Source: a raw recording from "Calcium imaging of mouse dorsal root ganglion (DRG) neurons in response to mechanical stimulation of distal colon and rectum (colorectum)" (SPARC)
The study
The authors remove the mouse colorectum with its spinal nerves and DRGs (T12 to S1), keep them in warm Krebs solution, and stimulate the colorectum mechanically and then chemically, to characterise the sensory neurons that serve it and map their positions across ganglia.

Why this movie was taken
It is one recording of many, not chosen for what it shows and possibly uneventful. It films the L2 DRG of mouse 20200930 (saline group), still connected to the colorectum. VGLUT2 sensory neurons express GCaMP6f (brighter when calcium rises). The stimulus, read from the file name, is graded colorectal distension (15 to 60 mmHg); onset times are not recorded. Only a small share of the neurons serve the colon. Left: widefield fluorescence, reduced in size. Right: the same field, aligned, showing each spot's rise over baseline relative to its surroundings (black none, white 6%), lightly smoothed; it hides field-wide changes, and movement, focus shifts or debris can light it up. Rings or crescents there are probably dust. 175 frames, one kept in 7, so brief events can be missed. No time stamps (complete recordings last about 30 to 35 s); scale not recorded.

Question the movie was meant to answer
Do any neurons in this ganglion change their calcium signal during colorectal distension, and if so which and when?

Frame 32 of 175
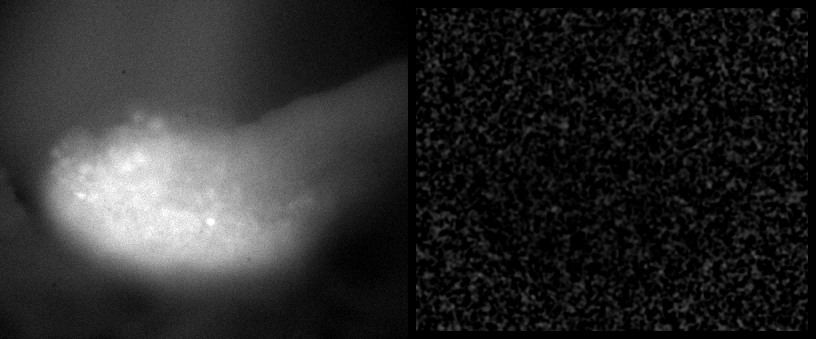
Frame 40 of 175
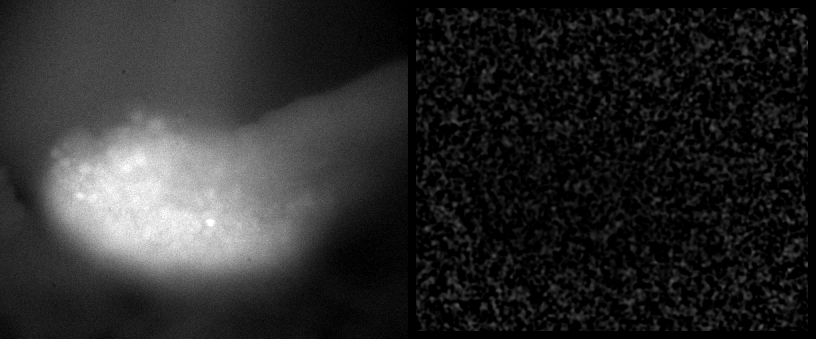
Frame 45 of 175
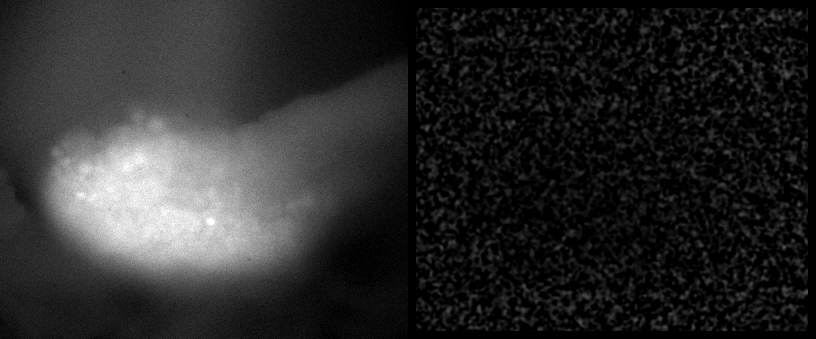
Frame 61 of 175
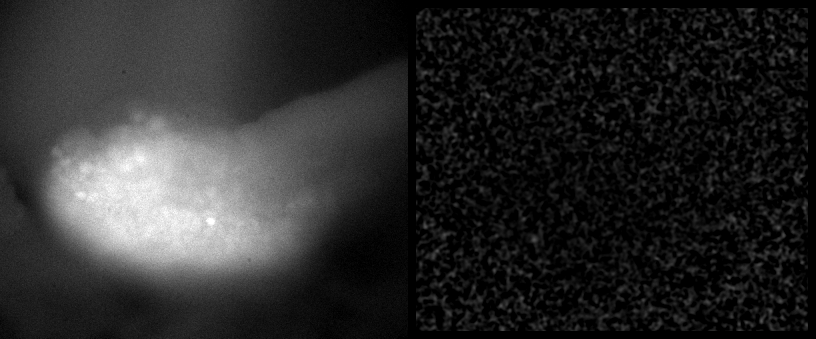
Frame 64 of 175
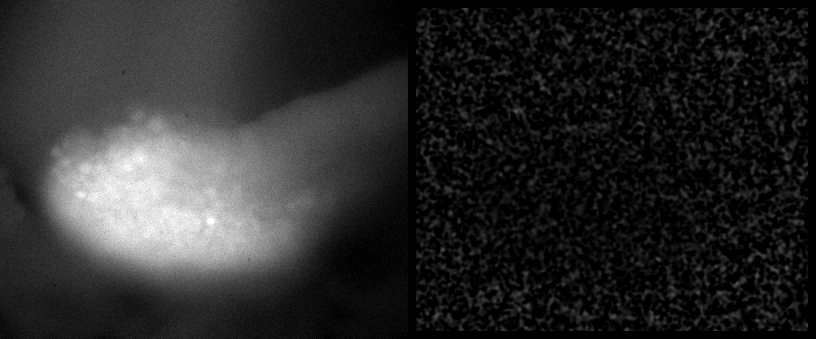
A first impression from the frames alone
One small neuron is active in and just after the first displacement, silent through the next three, then fires two isolated calcium transients. Seen: a compact spot at one tissue position is weak but recognisable at frames 30, 32, 35 and 40, absent at the sampled frames from 45 to 135, clear at 140, faint at 145, and strongest at 159 to 160, then lost by 165. Established: GCaMP6f rising fast and clearing over about a second fits a brief burst in a DRG soma. Inference: the order is the reverse of a stretch-encoding afferent. Spontaneous firing is simplest, but suppression during strong stretch with rebound, an after-discharge, or a mechanical pull on the axon changing spike invasion of the soma are possible. A shift out of focus does not easily explain the silence, because the cell is also quiet in the pauses after the second and third releases, although those pauses are short.

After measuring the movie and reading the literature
One ganglion neuron fires without following bowel stretch
In a mouse sensory ganglion filmed while the bowel was stretched, one small neuron brightened briefly twice after the stretching ended, but in one other recording of the same ganglion what is probably the same cell brightened during a stretch, so ordinary sporadic firing explains it better than silencing by stretch.

What could not be tested comes first. There is no undistended recording of this ganglion, no repeat at this focal plane, no pressure trace and no proof that the cell serves the colon.

In the main film one small neuron gives two clean calcium transients, peaking near 4% at frame 140 and 5% at frame 160. Both exceed all 2,152 control positions, keep a fixed, cell-sized footprint, and occur while the tissue is still. They appear in the unaligned deposited panel, so alignment and the smoothed display did not create them. One frame in seven cannot invent eight-frame events, but it could hide brief ones during the 'silence', and camera noise sets a floor near 1% per frame. Size and length match published one-spike transients here.

The earlier plateau is probable but ambiguous. It exceeds later pauses at the same tissue position, yet the trace is already raised before the first displacement and drops exactly when the second moves the tissue. The apparent dip during holds mostly disappears once position and bleaching are regressed out. A gap this long arises in 37% of random placements of three events.

The useful comparison is the one other film of the same ganglion, Lyr1. Shared dust suggests the same camera and thus a separate run, an inference. Within about a pixel of our cell, a blurred spot brightens from about frame 60 to 70. Restricting the test to still frames inside the second hold, the rise is 1.48% and no other tissue neighbourhood matches it. So, if this is the same cell, it is silent in holds 2 to 4 in one run and active in one hold in the other: one counterexample in one of one comparison film.

Two measurements pull the other way. Lyr1 also shows a slow late rise at this place, beyond controls before motion regression and about one residual sd after it, so delayed discharge is not excluded. And the Lyr1 spot is broader, so two neurons stacked in depth remain possible.

I put sporadic firing at about 75%, delayed discharge at 12% and stretch suppression at 5%. The cause of firing is untested, and the claim covers one cell in two films; four other opened films show other ganglia and support no rate.

The source paper describes evoked classes only. Spontaneous transients in about a tenth of control DRG neurons (PMC11017743) and baseline firing in the splanchnic colonic nerve (PMC10010921) are known. Nothing new remains beyond one further example, and a caution that a single distension series can make sporadic firing look stimulus-locked.

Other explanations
1. Suppression by stretch with rebound: for, the order in 1 of 2 films. Against, the Lyr1 transient begins in a hold, the dip in holds goes with motion regression, the gap is unremarkable. About 0.05. 
2. After-discharge or delayed effect of the largest step: for, both late events come within about 7 s of the last displacement, and Lyr1 has a slow late rise from about frame 150. Against, that rise is slow, later, and small after regression; a discrete pair of events does not repeat. About 0.12. 
3. Movement, focus, dust or processing for the late events: against, still tissue, fixed compact footprint, raw trace agrees. About 0.02. For the early plateau, background or bleaching differences remain serious, about 0.4. 
4. Two neurons stacked in depth, one per film (cuts across the others): centres agree within about 1 px but the Lyr1 spot is broader (sigma ~3 against ~2). About 0.1-0.15; it would leave stretch suppression untested rather than supported. 
5. The two films are simultaneous planes rather than separate runs: disfavoured by shared dust and different transitions, though step onsets agree within one frame, as program control would also give. About 0.1. One cell could then not be silent and active at 60-70, so two cells would be needed. 
Remainder (about 0.06): low-rate firing modulated by distension in a way these films cannot show.

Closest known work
Nearest: PMC11017743 (opened, passages): spontaneous DRG transients with GCaMP6s in vivo, about 10% of neurons in control mice. Same phenomenon; L4, in vivo, no bowel. Left as new: nothing beyond one more example in an ex vivo L2 ganglion. 
PMC7991386 (opened): same preparation and sensor; single-spike transients above 3.5%, 1.31±0.19 s; evoked cells only. 
PMC6513768 (opened, passages): same group, L5-S1; more than 3% per spike, back in 1-2 s. 
PMC10010921 (opened, passages): baseline firing of about 12-16 spikes/s in the whole ex vivo splanchnic colonic nerve; multiunit, not somata. 
PMC3791392 (opened, passages): stretch evokes ongoing transients in colonic afferent endings, the opposite sign. 
Searches for afferents silenced by distension returned no matching title; PMC6288476 opened, no match.

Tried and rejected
(a) First automatic search: 80 positive and 82 inverted hits in the main film, movement-dominated, and 480x532 movies split on the wrong axis. Redone with vertical split, dust mask, motion regression and quiet frames; still near inverted counts overall. (b) Main-film traces at (114,187) and (258,248) lie on dust; (192,80), (218,212), (225,207) follow the steps: movement. (c) Main time course sought near the cell in Lyr1: best correlation 0.67, within the null (95th percentile 0.69). (d) Lyr1 spots as a drifting particle: two fixed centres overlapping in time. (e) My first statement that Lyr1 has no late signal here was too strong: a check finds a slow rise after about frame 150. (f) Lyr1 60-69 against a wider baseline is less exceptional (0.28% of positions as large), because other places move in that span; the in-hold test is the clean one.

